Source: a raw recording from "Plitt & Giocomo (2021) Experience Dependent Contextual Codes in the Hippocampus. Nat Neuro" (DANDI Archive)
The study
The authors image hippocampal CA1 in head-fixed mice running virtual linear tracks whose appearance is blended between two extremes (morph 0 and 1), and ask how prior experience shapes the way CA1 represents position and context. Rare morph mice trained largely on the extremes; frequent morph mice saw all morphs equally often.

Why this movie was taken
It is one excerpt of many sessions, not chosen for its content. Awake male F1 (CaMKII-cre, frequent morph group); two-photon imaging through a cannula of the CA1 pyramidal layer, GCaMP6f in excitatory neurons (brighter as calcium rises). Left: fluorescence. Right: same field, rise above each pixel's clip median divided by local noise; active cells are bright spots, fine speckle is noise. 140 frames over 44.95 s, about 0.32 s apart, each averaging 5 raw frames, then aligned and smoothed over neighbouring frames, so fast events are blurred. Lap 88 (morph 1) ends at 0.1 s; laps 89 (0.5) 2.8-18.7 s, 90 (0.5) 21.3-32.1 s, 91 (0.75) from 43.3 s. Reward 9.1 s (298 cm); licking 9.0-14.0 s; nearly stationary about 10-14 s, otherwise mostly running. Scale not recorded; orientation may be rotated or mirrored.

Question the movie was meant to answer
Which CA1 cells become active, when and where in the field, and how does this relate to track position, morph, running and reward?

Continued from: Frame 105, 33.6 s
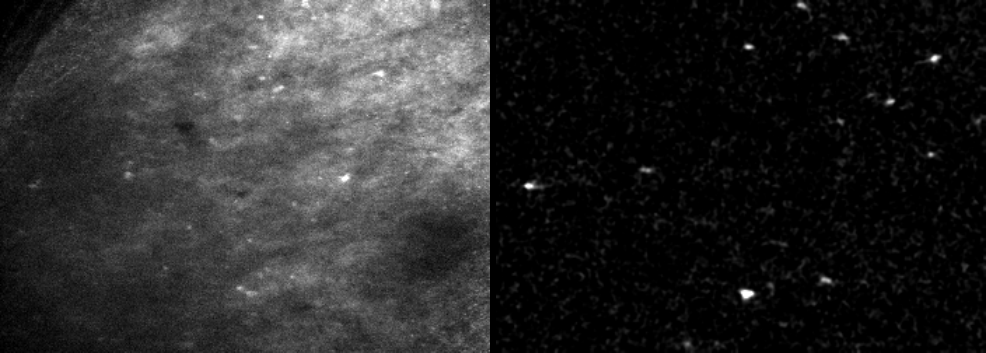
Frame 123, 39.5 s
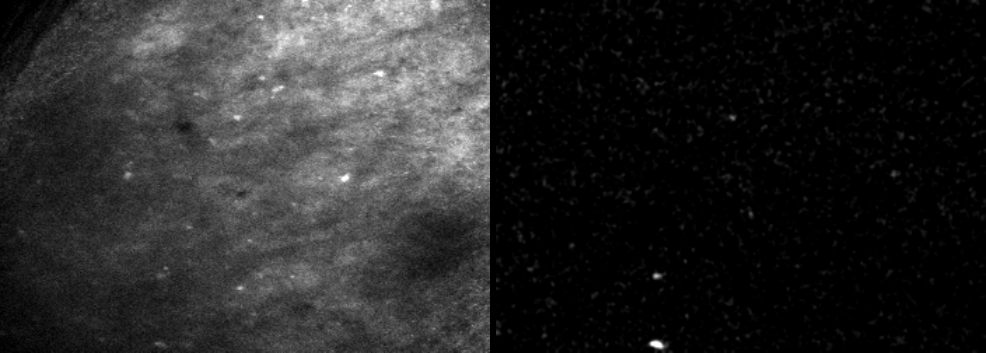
CA1 narrows, rebounds and narrows again in this much longer gap, with no track being traversed, and several cells that return had fired earlier. The 33.6 s group has almost all faded by 34.6 s, leaving an upper-edge body that holds through 35.9 s and is gone by 36.5 s. It is the brighter-tissue cell that fired before lap 89, and both times it rose about two seconds after a lap ended.

At 35.6-36.5 s activity widens to about a dozen sites. The close pair from lap 89 lights up and stays active for about four seconds, which suggests repeated bursts. With it, the same four dim-part neighbours that fired at 7.1-7.8 s are active together, as they were at no other time. This may be a mid-track group recurring off the track; a slight focus change could contribute, because speckle on that side rises both times.

By 37.5 s few cells remain. A dim-part cell is strong at 37.5-38.5 s before declining, and a lower-edge cell weakens, then surges from 38.5 s, probably firing again, though motion at the field edge could contribute.

The mouse runs at about 30-50 cm/s throughout, so immobility cannot explain the sparse stretches. Lost track cues may. The recurring firing could reflect elapsed time, distance run or internal state.

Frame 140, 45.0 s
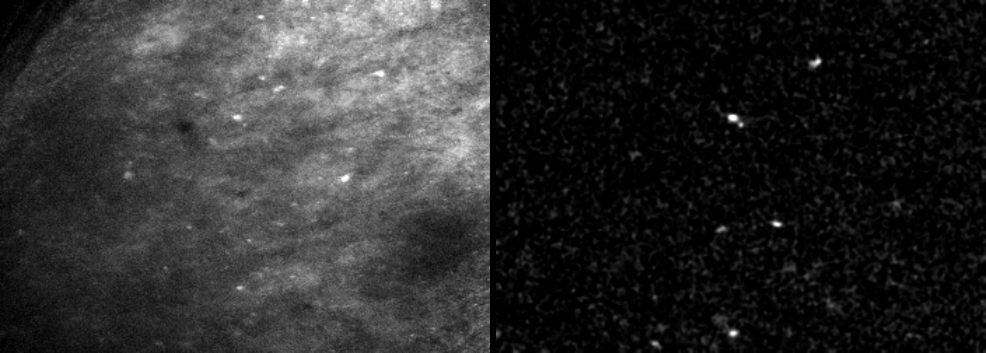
CA1 nearly empties late in the gap, then recruits cells around entry to the morph 0.75 lap at 43.3 s, several of them known from earlier laps. A brighter-tissue cell near the upper edge builds from 40.4 s, peaks at 41.1 s with a compact central cell, and is lost by 42.0 s. A lower cell active around reward on lap 89 fires with them, with no reward here, so it does not report delivery alone. The lower-edge cell dwindles, then partly recovers at 43.0 s, so it probably fired again.

Before entry, at 42.7-43.0 s, the lower neighbour of lap 90's early trio is strong, and it fades at once in the lap. The close pair also begins at 43.0 s, dips at 44.0 s and surges by 44.6 s, so its firing is not a response to the new morph.

The dominant early cell and its upper neighbour stay silent to 45.0 s. The mouse is slower, only 18 cm along at 44.0 s, but has probably passed 40 cm by the end, beyond where both fired on the morph 0.5 laps. Conversely, the brighter-tissue cell that appeared near 108 cm on those laps is strong by 44.3 s, near 25 cm. Morph could drive this difference, but so could lap-to-lap variability. One partial lap cannot separate them, nor show gradual versus abrupt remapping.

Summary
CA1 pyramidal cells combine CA3 and entorhinal input under local inhibition, and calcium entering during bursts brightens GCaMP6f. Few cells were active at any moment, and most lasted about one to three seconds before others replaced them. Turnover continued through the gaps between laps (0.1-2.8, 18.7-21.3 and 32.1-43.3 s), while the mouse kept running.

On lap 89 (morph 0.5) an early group peaked at 3.6-5.2 s, activity widened at 7.1-7.8 s, then moved to lower-edge cells near reward (9.1 s). CA1 quietened around 10-11 s, and a separate group with straight processes fired during the stop (about 12-14 s). New cells fired from 14.6 s. At lap end (18.4-19.1 s) the group that closed the morph 1 lap returned.

Lap 90 (0.5) recruited the same dominant early cell and upper neighbour by 21.7-22.0 s, followed by handovers at 24-28 s and sparse activity by 30.7-31.7 s, without that lap-end group. The long gap was broad, narrowed, widened at 35.6-36.5 s, then nearly emptied. Around entry to lap 91 (0.75) the close pair fired, but not the dominant cell.

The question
Partly. Which cells fired, and when and where in the field, is clear: active cells are scattered among silent ones and change within seconds. Position coding is well supported on the two morph 0.5 laps. The dominant and upper early cells rise within about 40 cm of entry, a brighter-tissue cell near 108 cm, and a lower-edge cell from about 200 cm. Time since entry is hard to exclude early in the lap, where speeds matched.

Morph dependence is unresolved. The lap-end group fired after morph 1 and morph 0.5, then failed after another 0.5 lap. On the partial 0.75 lap the dominant cell was silent. Running fits the quietening at 10-11 s, but cells fired while the mouse was still. Reward occurred once, and one reward-time cell began beforehand (8.1 s) and refired off the track (41.1 s). Gradual versus abrupt remapping remains unanswered.

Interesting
1. Nine sites fire together at the ends of laps 88 and 89 but not 90. Lap 90 had no reward or stop, so this ensemble may depend on outcome more than track appearance. In similar virtual tracks some CA1 sequences are anchored to reward and extend sparsely between laps (PMC12229899). Recurrence is fairly secure; the cause is not, and lap 88's reward is unknown here. Compare lap ends with and without reward across morphs.

2. Four neighbours and the close pair active at 7.1-7.8 s fire together again off the track at 35.6-36.5 s. This may be an internally driven recurrence. Confidence is low to moderate, because a slight focus change could help. Repeat with a second, activity-independent label.

3. The cell that appears near 108 cm on both 0.5 laps is strong near 25 cm on the 0.75 lap, while the dominant cell is missing. Individual neurons may follow morph differently, but the close pair, weak on lap 90 and active before lap 91 began, shows how much firing varies without it. Align many laps per morph by position and match speed.

4. A distinct group fires during the stop (12.0-14.2 s). It could reflect reward, licking or replay; the firing is fairly secure, the cause is not. Compare rewarded and unrewarded stops, with simultaneous electrical recording of ripples.

